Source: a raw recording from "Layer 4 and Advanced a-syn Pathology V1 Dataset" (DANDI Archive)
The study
The authors injected alpha-synuclein preformed fibrils, which seed Lewy-like aggregates, into mouse primary visual cortex (V1) and imaged neuronal calcium there in vivo, to follow layer 4 activity 3-6 months after injection and, in another mouse line, activity at an advanced stage of pathology.

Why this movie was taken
It is one of many routine runs, not chosen for what it shows. A live Scnn1a-Cre:GCaMP8s mouse was imaged by two-photon microscopy in V1, 5 months after injection; the file does not say whether it received fibrils or was a control. GCaMP8s, mainly in layer 4 excitatory neurons, brightens when they fire; it does not label aggregates. Left: fluorescence, fixed contrast. Right: same field, dF/F against each pixel's 30th percentile in this clip, 0% (black) to +200% (white); speckle is noise, embossed edges are tissue motion. The run is labelled DG, read as drifting gratings; stimulus times are not stored. 150 frames, 0.4 s apart (four 10 Hz frames averaged), cover 0-59.6 s of a longer run. Frames were rigidly aligned (largest shift 13 px) and lightly smoothed; bleaching is uncorrected. Scale and orientation are unknown.

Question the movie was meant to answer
During a visual stimulation run, which labelled cells, if any, change in brightness, when, and are any changes shared or separate?

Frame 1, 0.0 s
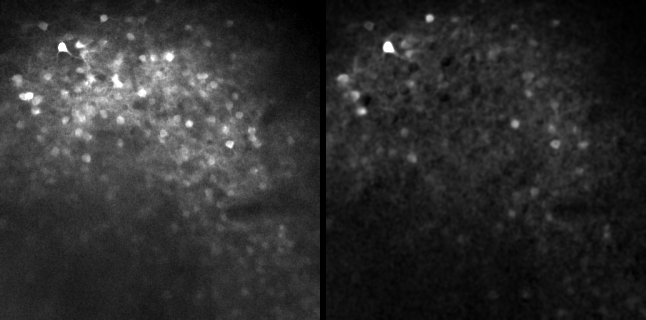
These are mainly layer 4 excitatory neurons of V1, which receive visual input from the thalamus and from each other and pass it on to the upper layers. When one fires, voltage-gated channels admit calcium, which GCaMP8s binds and reports as brighter fluorescence; the signal then decays as calcium is cleared, so at 0.4 s per frame a burst appears as a single rise rather than separate spikes. Drifting gratings typically drive V1 neurons selectively by orientation and direction, so the run can show whether cells respond separately or together. It cannot by itself reveal pathology, since aggregates are unlabelled and this mouse's treatment is unknown.

At the start, activity is sparse. Labelled somata and their neuropil fill a broad band of tissue, but only a few exceed their own baseline clearly. The strongest saturates the dF/F scale in its soma, with the signal extending into a tapering process, so calcium is probably raised in the proximal dendrite too. Several scattered somata are moderately elevated, while some bright cells are dark in dF/F, at or below baseline: resting brightness, which also reflects expression and focus, is not activity. The faint field-wide elevation could be neuropil activity or bleaching. Whether any cell is responding to a grating cannot be told yet.

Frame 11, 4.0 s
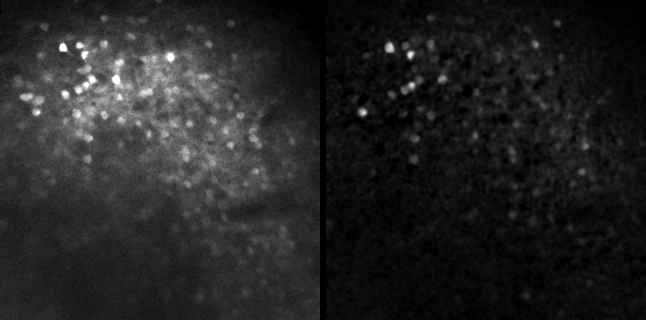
Some layer 4 neurons appear to become active as others fall quiet, but part of this exchange is probably tissue movement. Between 1.2 and 2.0 s, a short row of somata and a cell beside the strongest neuron rise together in dF/F and then hold for about 2 s. GCaMP8s usually decays within about a second, so a true response lasting this long would need continued firing, as a grating could provide.

In the same step, though, the far-left somata and several elsewhere fade, the general haze drops, and embossed edges appear. The strongest neuron gradually dims, and its process is lost from view by the end. A small shift in depth, which rigid alignment cannot correct, would swap cells in and out of focus like this. Activity is better supported in the cell beside the strongest neuron and in one soma of the row, since both were already brightening by 0.8-1.2 s. One lower-left soma stays elevated throughout. A shared visual response is not yet established.

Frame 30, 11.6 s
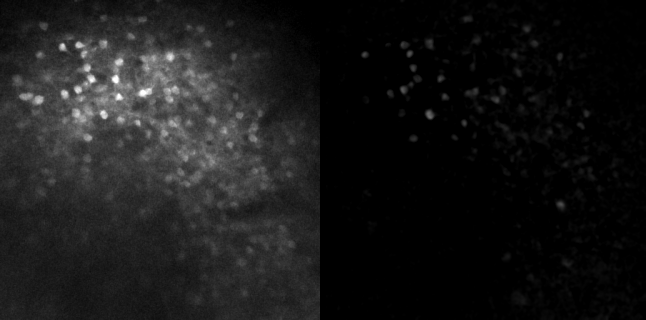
Individual layer 4 neurons are active at different times here, but small jumps of the imaged plane cut across several of their responses. One soma below the row starts to brighten at 4.4 s and is strongest at 5.2 s; one soma of the row rises at the same time, while most neighbours do not. Both drop at 5.6 s, when many cells change at once and the arrangement shifts slightly, so their fall cannot be read simply as calcium clearance. In that same step the strongest neuron rebrightens, with its process coming into view, so better focus may add to any firing. It stays high to 6.4 s, then declines smoothly to near baseline by about 11 s, as reduced firing would produce.

A more central cell, with fine processes showing, brightens at 8.0-8.4 s and wanes by 11.6 s, while another soma peaks at 10.8 s and is still the most elevated in the area at the end. These are better examples of separate firing.

From about 8.4 s many scattered somata are modestly raised together and stay so, even as the surrounding haze drops, returns and drops again. Meanwhile the lower-left soma, elevated through 6.4 s, disappears even from raw fluorescence. A changed focal plane probably explains much of this shared pattern, so it is weak evidence for a common visual drive.

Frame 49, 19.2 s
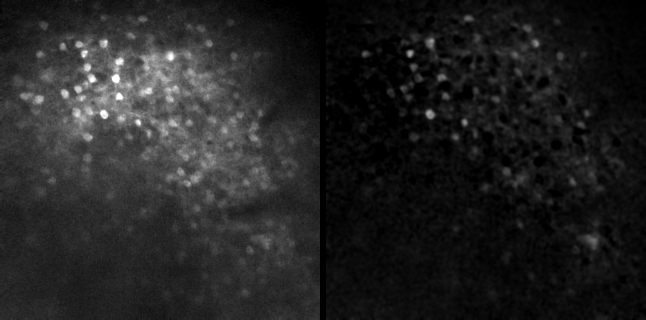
The imaged plane jumps at 13.2 s and then stays in its new position, so this interval shows a partly different set of layer 4 neurons, within which individual cells fire at different times. In that single 0.4 s step some somata sharpen and brighten, while the far-left pair, a central cell and others fade even from raw fluorescence. The tissue does not slide sideways enough to explain this, so the change is probably in depth, and the dimming of those cells is not silence.

Because the new plane is then steady, later differences are more informative. The soma below the row that was most elevated at 11.6 s fades by 14.4 s, rises partly with the haze at 15.6-16.8 s, falls again and flares to about twice its baseline at 19.2 s. Its nearby neighbour instead climbs sharply at 16.0 s, peaks at 16.4 s and is back down by 18 s. Focus would not readily produce this opposite timing at such short range, so separate bursts are likely.

The surrounding neuropil is raised around 12.8-13.2, 15.6-16.8 and 19.2 s and low in between. The later rises come with little change of plane, so shared axonal and dendritic activity, from a stimulus or arousal, is a better explanation for them than movement. The dark soma-sized spots within the haze are mostly cells the jump left out of plane.

At 19.2 s a diffuse patch at lower right brightens locally, perhaps neuropil or an out-of-focus cell.

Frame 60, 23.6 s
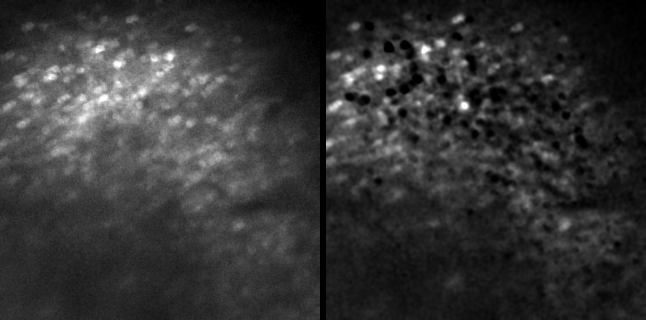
The imaged plane returns to its earlier position and the labelled layer 4 population quiets almost to baseline, then the brain moves abruptly, probably because the mouse moved. The soma below the row stays bright at 20.0 s and fades over about 2 s. At 20.8 s several nearby somata drop sharply while the far-left pair sharpens and brightens in raw fluorescence, undoing the jump of 13.2 s; most of that shared drop is therefore refocusing, although fewer spikes may contribute. At 21.6-22.0 s neuropil and most somata are near baseline, with no sign of a shared drive. The diffuse lower-right patch wanes but outlasts most somata, too long for one brief burst.

Neuropil rises by about a fifth at 22.8 s with few matching somatic flares, while the resting cells are still in register. Displacement is therefore a weak explanation, and real neuropil activity just before the movement, from arousal or a stimulus, is better supported. In other mice, running raises excitatory calcium responses during visual stimulation in layer 4 as in layer 2/3 [PMC5030095]. At 23.6 s somata are smeared and dark spots mark where resting cells sat, while other somata appear between them, so the plane is leaving those cells rather than the cells being inhibited.

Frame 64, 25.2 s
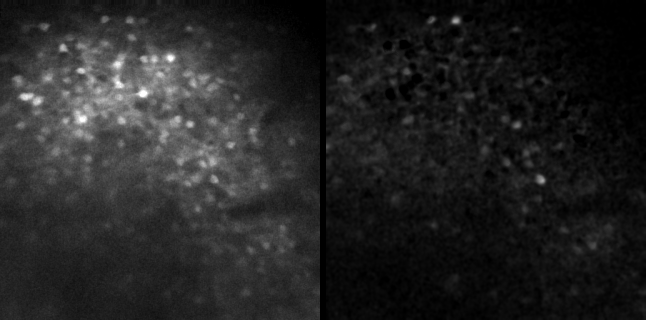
The tissue is displaced for just over a second and then largely returns, with no clear sign that the population fired together. When motion blur clears at 24.0 s, sharp somata appear in an arrangement unlike the resting one, while the dark spots stay where cells normally sit. No sideways slide brings the two patterns together, so the plane has probably moved in depth to partly different layer 4 neurons. Somata smear again at 24.4-24.8 s, suggesting continued movement.

By 25.2 s familiar cells, including the far-left pair, are back. The neuropil falls by about half within one 0.4 s step, together with this return, so changed depth probably explains part of it. Calcium clearance could also act this fast, since GCaMP8s can lose half its signal in about 0.2 s in fly neurons [PMC10060165]. The neuropil does not reach baseline but returns to the raised level it had just before the movement, so some stimulus- or arousal-related activity may persist beneath the displacement. A few upper-left cells remain dark, probably still out of plane. One soma in the lower-right part of the labelled band stands out, a possible separate burst, though it could also be newly in focus.

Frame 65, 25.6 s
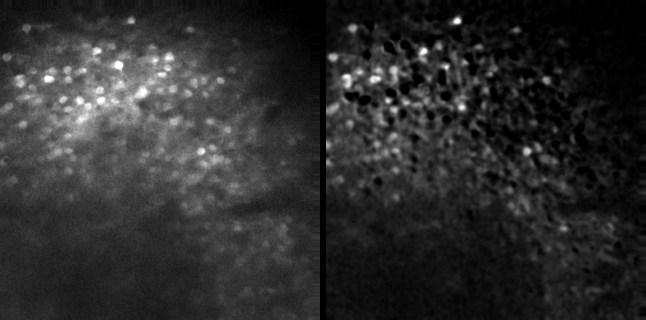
The brain moves again within a single 0.4 s step, so the return at 25.2 s was only a pause in a longer bout of movement, and this is not a population of layer 4 neurons firing at once. Dark soma-shaped spots now mark where the far-left pair and many other cells sat, while sharp somata appear between them in a different arrangement. A dark, vessel-like gap at the right of the band stays roughly in place, so sideways displacement alone is a poor explanation; the plane has probably moved in depth to partly different neurons. Firing cannot rearrange somata, nor would silence erase resting GCaMP8s fluorescence this fast.

The neuropil also looks brighter, mainly on the left. Movement-related arousal could contribute, but the changed plane hides it. The lower-right soma that stood out at 25.2 s is no longer seen at its former position, so whether it was bursting cannot be tested here.

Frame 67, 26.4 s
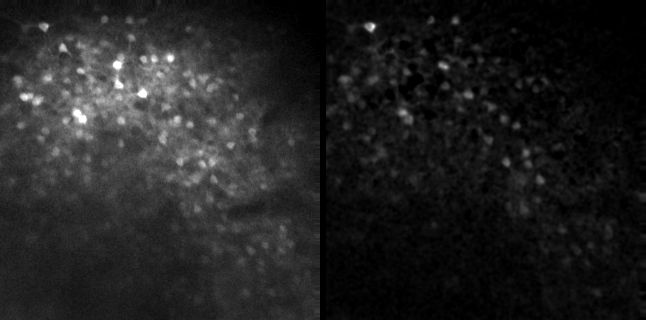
The imaged layer 4 neurons return towards their usual plane as the brain settles, so most of this change is again tissue movement rather than a shared burst. At 26.0 s the displaced arrangement persists, although the lower-left bright pair is already reappearing in raw fluorescence, which suggests that this frame averages across the start of the return. By 26.4 s the far-left pair is back, and many cell-shaped gaps have filled. A cluster in the upper-left part of the band remains dark, probably because those cells are still out of plane rather than silenced.

The raised neuropil declines in steps, by about a third at 26.0 s and by about a third again at 26.4 s, and is still above baseline once the resting cells are back. The change in depth probably explains part of the fall, but a real neuropil signal that is slowly clearing would behave in the same way.

Against this quieter background, an upper-left soma with visible processes rises strongly, to more than twice its baseline, and the lower-left pair and several scattered somata towards the lower right are also raised. Some may be firing after the movement, but sharper or altered focus could look the same; continued fluorescence with stable tissue would be needed to tell.

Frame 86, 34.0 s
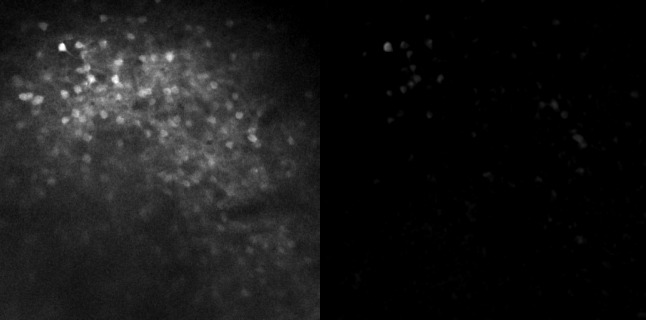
Individual layer 4 neurons brighten at staggered times as the tissue settles, until the imaged plane jumps again at 32.4 s. The upper-left soma with visible processes fades to less than half of its rise by 27.6 s while the arrangement barely changes, as calcium clearance would produce. One lower-right soma peaks at 26.8 s, bright even in raw fluorescence, and has lost about half by 27.6 s while still outlasting the haze; this makes firing likely there too. The dark upper-left cluster is near baseline again by 28.8 s, supporting displacement rather than silencing.

From 28.4 s the neuron that was strongest at the start of the movie is raised again along with its process, and its soma stays raised to 34.0 s. Repeated firing could sustain this, but so could better focus. A lower-left soma rises sharply at 31.6 s and peaks at 32.0 s, before the jump, so its rise is probably firing; its fall at 32.4 s coincides with the jump and is less readable. A cell at the band's right edge flares at 32.8 s.

At 32.4 s several upper-left somata appear together while the lower-left pair and a bright central cell fade from raw fluorescence, all within one 0.4 s step. The swap suggests new cells entering focus, not shared visual drive. The neuropil rises at 31.6-32.4 s, then falls to baseline by 33.2 s.

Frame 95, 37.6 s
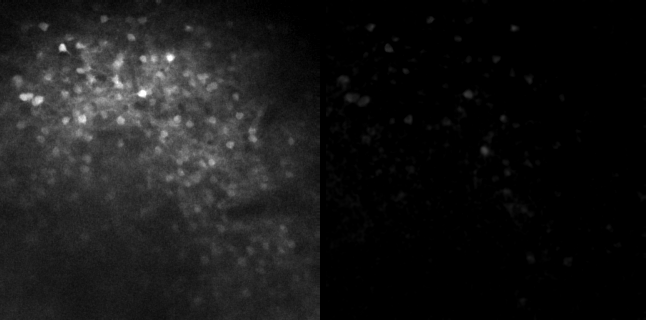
The imaged plane steps back in depth at 36.0 s, returning one set of layer 4 neurons to focus as another leaves. The upper-left group persists to 35.6 s and is mostly gone in the next 0.4 s, when a bright central soma strengthens in raw fluorescence and the far-left pair sharpens. This abrupt reversal supports the earlier focus reading. One former group member leaves a dark spot within the haze, more likely out of plane than inhibited. One upper-left soma nevertheless brightens gradually from 34.4 to 35.2 s while its neighbours change little, so it may have fired before the swap.

Separate firing is more plausible in two cells. A soma below the returning central cell appears by 36.0 s, is strongest around 36.8 s and wanes by 37.6 s; another at the band's upper edge flares at 36.8 s and then dims. The neuropil is weakly raised at 35.2 and again at 36.0-36.8 s, then reaches baseline by 37.6 s. Shared input could contribute, and these small changes continue on both sides of the step, but a common visual drive remains unproven.

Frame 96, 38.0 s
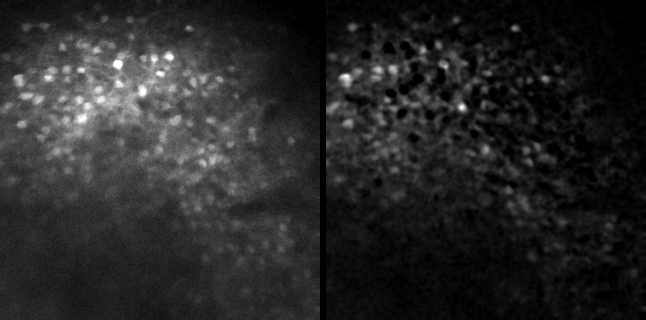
The brain probably moves abruptly again, carrying the imaging plane to partly different layer 4 neurons, much as in the earlier bout. Within one 0.4 s step, sharply bounded dark spots replace many upper-left somata, including the isolated bright cell near the band's upper edge, which also disappears from raw fluorescence. The far-left pair dims and leaves a dark patch, while other somata appear in the gaps. The vessel-like gap and a few bright central somata stay roughly in place, so a change in depth fits better than a sideways slide; inhibition would not erase resting GCaMP8s fluorescence this fast.

The neuropil rises too, again mostly on the left. It had just fallen to baseline, so no build-up is seen before this movement, unlike at 22.8 s. Arousal-related activity could add to the haze, but newly imaged tissue explains it equally well. A small, strongly raised spot below the bright central soma could be a firing cell or one newly in focus; a shared response cannot be inferred here.

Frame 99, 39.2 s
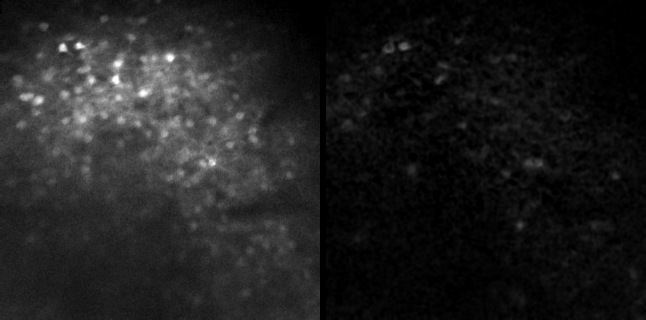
The brain holds its displaced position for roughly a second and then returns, briefly showing a partly different set of layer 4 neurons whose activity can be compared. From 38.0 to 38.8 s the dark, cell-shaped spots stay in place. Within this arrangement many somata, mainly on the left, and the neuropil brighten together at 38.4 s and then mostly dim. The arrangement is also furthest from the resting one at 38.4 s, so a depth excursion peaking then explains much of this, though shared drive or movement-related arousal could add to it. The far-left pair's dark patch begins to fill by 38.8 s.

Differences between cells are more telling. A lower-right soma flares at 38.4 s, to about two and a half times its baseline, and stays bright at 38.8 s as most others wane, while the spot below the central soma fades early. Separate firing is plausible in both.

By 39.2 s the resting arrangement is back, and the neuropil falls by almost two-thirds within one step, again favouring refocusing, although it remains slightly raised. An upper-left pair is modestly raised, but its rim-like outline could reflect residual displacement.

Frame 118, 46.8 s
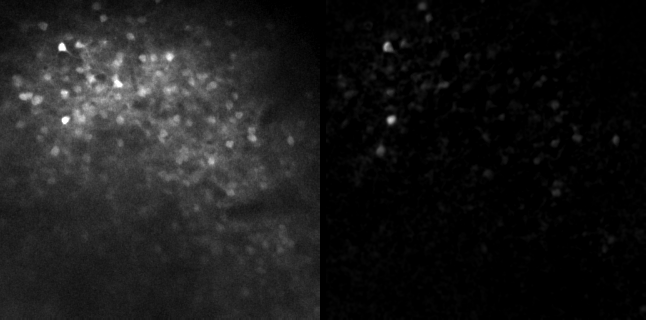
With the tissue steadier, one layer 4 neuron probably enters a period of sustained firing while most others stay near baseline. This soma, the lower-left cell that also brightened near 32 s, is only faintly raised to 42.0 s, jumps to about two and a half times its baseline at 42.4 s, bright even in raw fluorescence, and stays high to 46.8 s with a renewed rise at 45.6 s. GCaMP8s would normally clear sooner after a single burst, so repeated spiking is likely. Refocusing is a weak explanation because the arrangement of cells hardly changes across that rise.

A soma near the right edge flares in the same 0.4 s step and, unlike the sustained cell, has mostly decayed by 43.6 s. The neuropil and a few other somata rise slightly with them. Some shared input at 42.4 s is therefore possible, although the two cells then follow different courses.

Other neurons are separate. Two somata in the lower-right part of the band rise at 39.6 s, are bright through 40.8 s and have largely faded by 43.2 s. In the upper-left pair noted at 39.2 s, the one that was strongest at the start of the movie stays elevated with repeated rises, its process visible intermittently, while its partner dims; ongoing firing or better focus could explain the persistence. A lower-left soma is raised at 46.8 s.

The neuropil drops to baseline at 41.2-42.0 s, is briefly raised at 42.4-42.8 s and recovers only weakly after that, so separate activity is better supported overall than a lasting shared visual drive.

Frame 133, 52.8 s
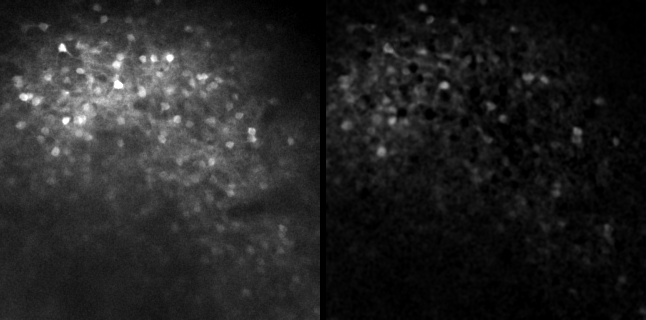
Several layer 4 neurons are now active in overlapping but unequal time courses, and the imaged plane probably shifts slightly as they begin. At 47.2 s the lower-left soma, the right-edge soma, the bright central cell and one member of the short upper row all rise within one 0.4 s step, while some left-sided somata fade from raw fluorescence and fine neurites sharpen. The new arrangement then persists, so a small change in depth contributes to this shared onset, although shared input cannot be excluded.

The later courses differ in a steadier plane and are better evidence of separate firing. The lower-left soma peaks at 47.6 s and decays. The upper-left soma and its process are strongest at 48.8-49.2 s, as are the right-edge soma, which had dipped in between, and another member of the upper row. The bright central cell peaks at 49.6-50.0 s and stays raised. The previously sustained soma is brightest at 47.2 s, wanes gradually and is still raised at 52.8 s. A cell near the band's right side rises later, by 52.0 s. Partly shared input is possible, but one synchronous response does not fit.

The neuropil is raised at 47.2 s, falls by 48.0 s, recovers in part near 48.8 s, reaches baseline at 50.4-50.8 s while several of these somata remain raised, and rises again at 51.6 and 52.8 s. Dark soma-sized spots within the haze could be cells out of plane after the shift or quiet cells amid active neuropil, because black means only at or below baseline.

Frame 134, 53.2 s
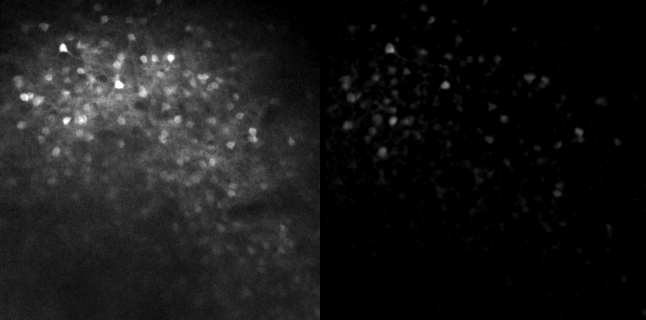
The diffuse signal around the active layer 4 neurons collapses within one 0.4 s step, by about a sixth across the whole field, while several somata remain raised above their baselines. The bright central soma keeps its excess over the surrounding neuropil, so it is probably still firing or still clearing calcium from recent spikes. A lower-left pair member and the lower-left soma dim but stay raised, as do the paired cells near the right edge. Somatic calcium and neuropil are therefore partly separable here.

The upper-left soma fills out while its process fades, and the far-left pair stays sharp; with such reshaping, a small shift in position or focus is more likely than new bursts.

The haze also drops below the labelled band, where few cells are visible, in proportion to the local brightness. Stray stimulus light would add a similar amount everywhere and does not fit. The contrast of individual cells falls less than the haze, so a uniform loss of signal is not a full explanation either. A fall in neuropil calcium shared across the field is the likelier cause, and in layer 2/3 of other mice neuropil fluctuations are coherent over at least 200 micrometres [PMC5519560]; altered focus may add to it. The dark spots merge into the now-black surroundings, so whether those cells were quiet or displaced stays unresolved.

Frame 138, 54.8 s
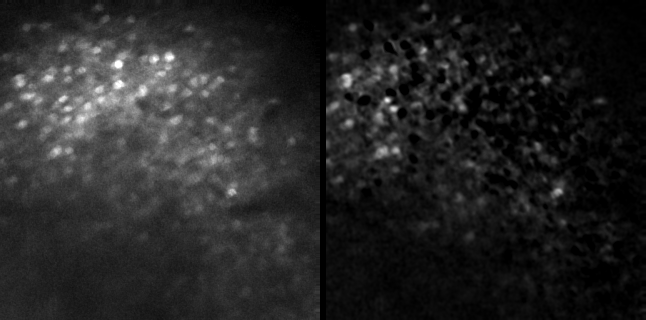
The active layer 4 neurons dim slightly until 54.0 s, as calcium clearing after reduced firing would produce, before the brain moves abruptly for a third time. One right-edge soma instead brightens through 53.6-54.0 s while its surroundings stay dark, then wanes, so a separate burst is plausible.

At 54.4 s familiar somata coexist with newly visible ones, probably because the frame averages across the start of the movement. By 54.8 s the upper-left soma and its process are gone from raw fluorescence, leaving a dark imprint of both. Silence would not remove its resting GCaMP8s signal this fast, so displacement clearly explains this dark spot. A soma now appears above the dimmed central cell, and another beside the lower-left soma, as expected if the plane moved in depth.

Neuropil rises mainly on the left, only faintly by 54.0 s and strongly with the movement; arousal may contribute. A lower-right soma is also bright at 54.4-54.8 s. It was already raised at 54.0 s, when the tissue was still in its usual arrangement, so it may have begun firing before the shift, and the displacement then adds to its brightness. It lies several cell diameters from the soma that flared at 38.4 s, so it says nothing about that earlier flare.

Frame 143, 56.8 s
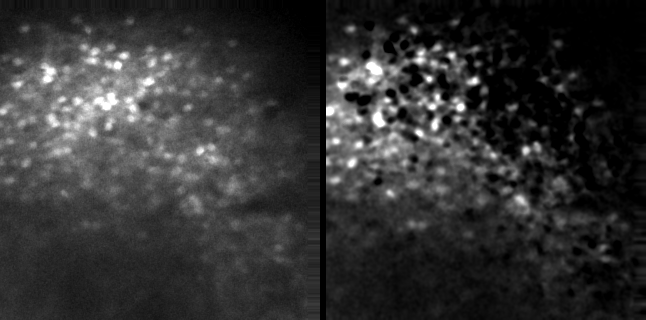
The brain keeps moving for at least 2.4 s, longer than either displaced stretch of the earlier bouts, and brings at least two partly different sets of layer 4 neurons into view. From 54.8 to 55.2 s many left-sided somata brighten together as the tissue sharpens, so focus could explain it as well as shared or arousal-related firing. The arrangement then largely holds to 55.6 s, when a far-left soma brightens further while several neighbours dim; separate firing is plausible, though small depth changes remain possible.

At 56.0-56.4 s the somata smear and lose contrast, so their dimming cannot be read as silence; the pattern at 56.0 s is closest to the resting one, which suggests that the plane partly returns before leaving again. By 56.8 s sharp cells appear in the arrangement least like the resting one so far in the movie, so this is probably the largest excursion in depth: some cells match those at 55.2 s, but the lower-left pair is gone from raw fluorescence. Resting cells' dark imprints persist. Neuropil rises on the left as the upper right falls below baseline, probably because the displaced plane cuts the labelled layer differently across the field. Real neuropil activity may be hidden within this.

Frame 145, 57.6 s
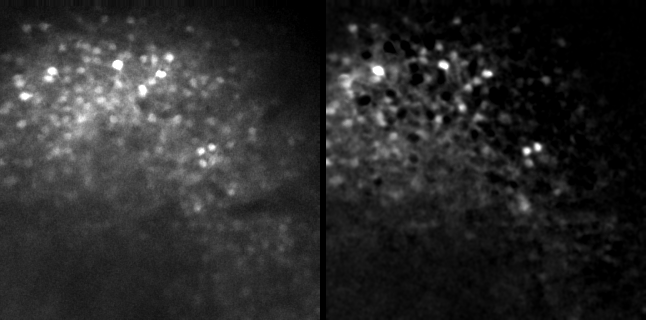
The brain moves back towards its usual depth, but the return is incomplete, so most of the simultaneous dimming among these layer 4 neurons is probably refocusing rather than shared silence. At 57.2 s the displaced somata weaken while a few resting cells reappear among them, as expected if the frame averages across the return. By 57.6 s somata are sharp again. At the far left, one dark imprint fills with a soma that is bright in raw fluorescence and already about twice its baseline, while the imprint beside it stays dark, as do several upper-left ones. Refocusing alone should return a resting cell to its baseline, so this soma is probably active as well.

The left-sided neuropil falls mainly between 57.2 and 57.6 s, together with this change in plane. Calcium clearance may contribute.

A tight group of lower-right somata, an upper-central soma and one at its right are strongly bright by 57.6 s as most cells dim. Their rise above their own baselines makes firing plausible, perhaps partly shared within the group, but the plane is still unsettled. The bright upper-left soma persists throughout and narrows, so sustained calcium and changing focus may both contribute.

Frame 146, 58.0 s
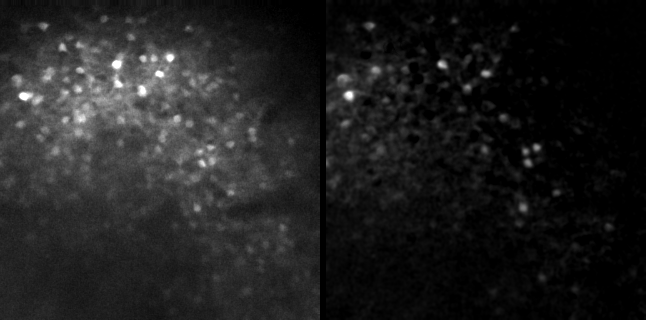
The brain settles further towards its usual depth, so the shared dimming of neuropil and many layer 4 somata is again probably mostly refocusing. The partner of the far-left soma reappears in raw fluorescence near its baseline, and most upper-left imprints fill or become faint. A few central ones persist, so some cells are probably still out of plane. The bright upper-left soma largely fades from raw fluorescence as resting cells return, which makes it more likely a neuron brought in by the displaced plane than one firing throughout.

The far-left soma does the opposite. It was already raised at 57.6 s and now climbs further, to nearly three times its baseline, and is the most strongly raised cell even though its partner returns only to baseline. A burst is plausible, though fine refocusing could add to it. In the lower-right group, two somata lose more than half of their rise while the third falls only slightly; this weakens the idea of shared firing. Calcium clearance could explain the two falls, but so could the shifting plane.

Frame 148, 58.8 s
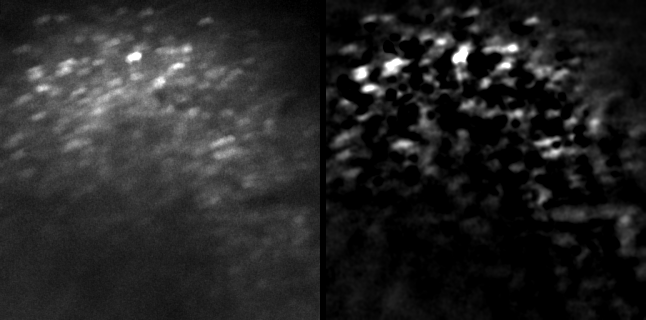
The brain moves again before it has fully settled, so the return at 58.0 s was only a pause and the burst of brightening here is not layer 4 neurons firing together. At 58.4 s the neuropil rises mainly on the left, dark imprints replace many resting cells and other somata appear between them, the pattern of earlier depth shifts. The strongly raised far-left soma can no longer be followed, so its suspected burst stays untested.

By 58.8 s somata are drawn into parallel streaks, showing movement within the averaged frame. The bright central cell and what are probably members of the lower-right group shift in a similar direction, and tissue brightens along the vessel-like gap's usual place. This points to a sideways slide that alignment did not remove, on top of any depth change; in earlier bouts the gap had stayed roughly in place.

The neuropil haze also breaks into black patches, which cannot be read as inhibition. Arousal-related firing may accompany the movement but cannot be separated from it.

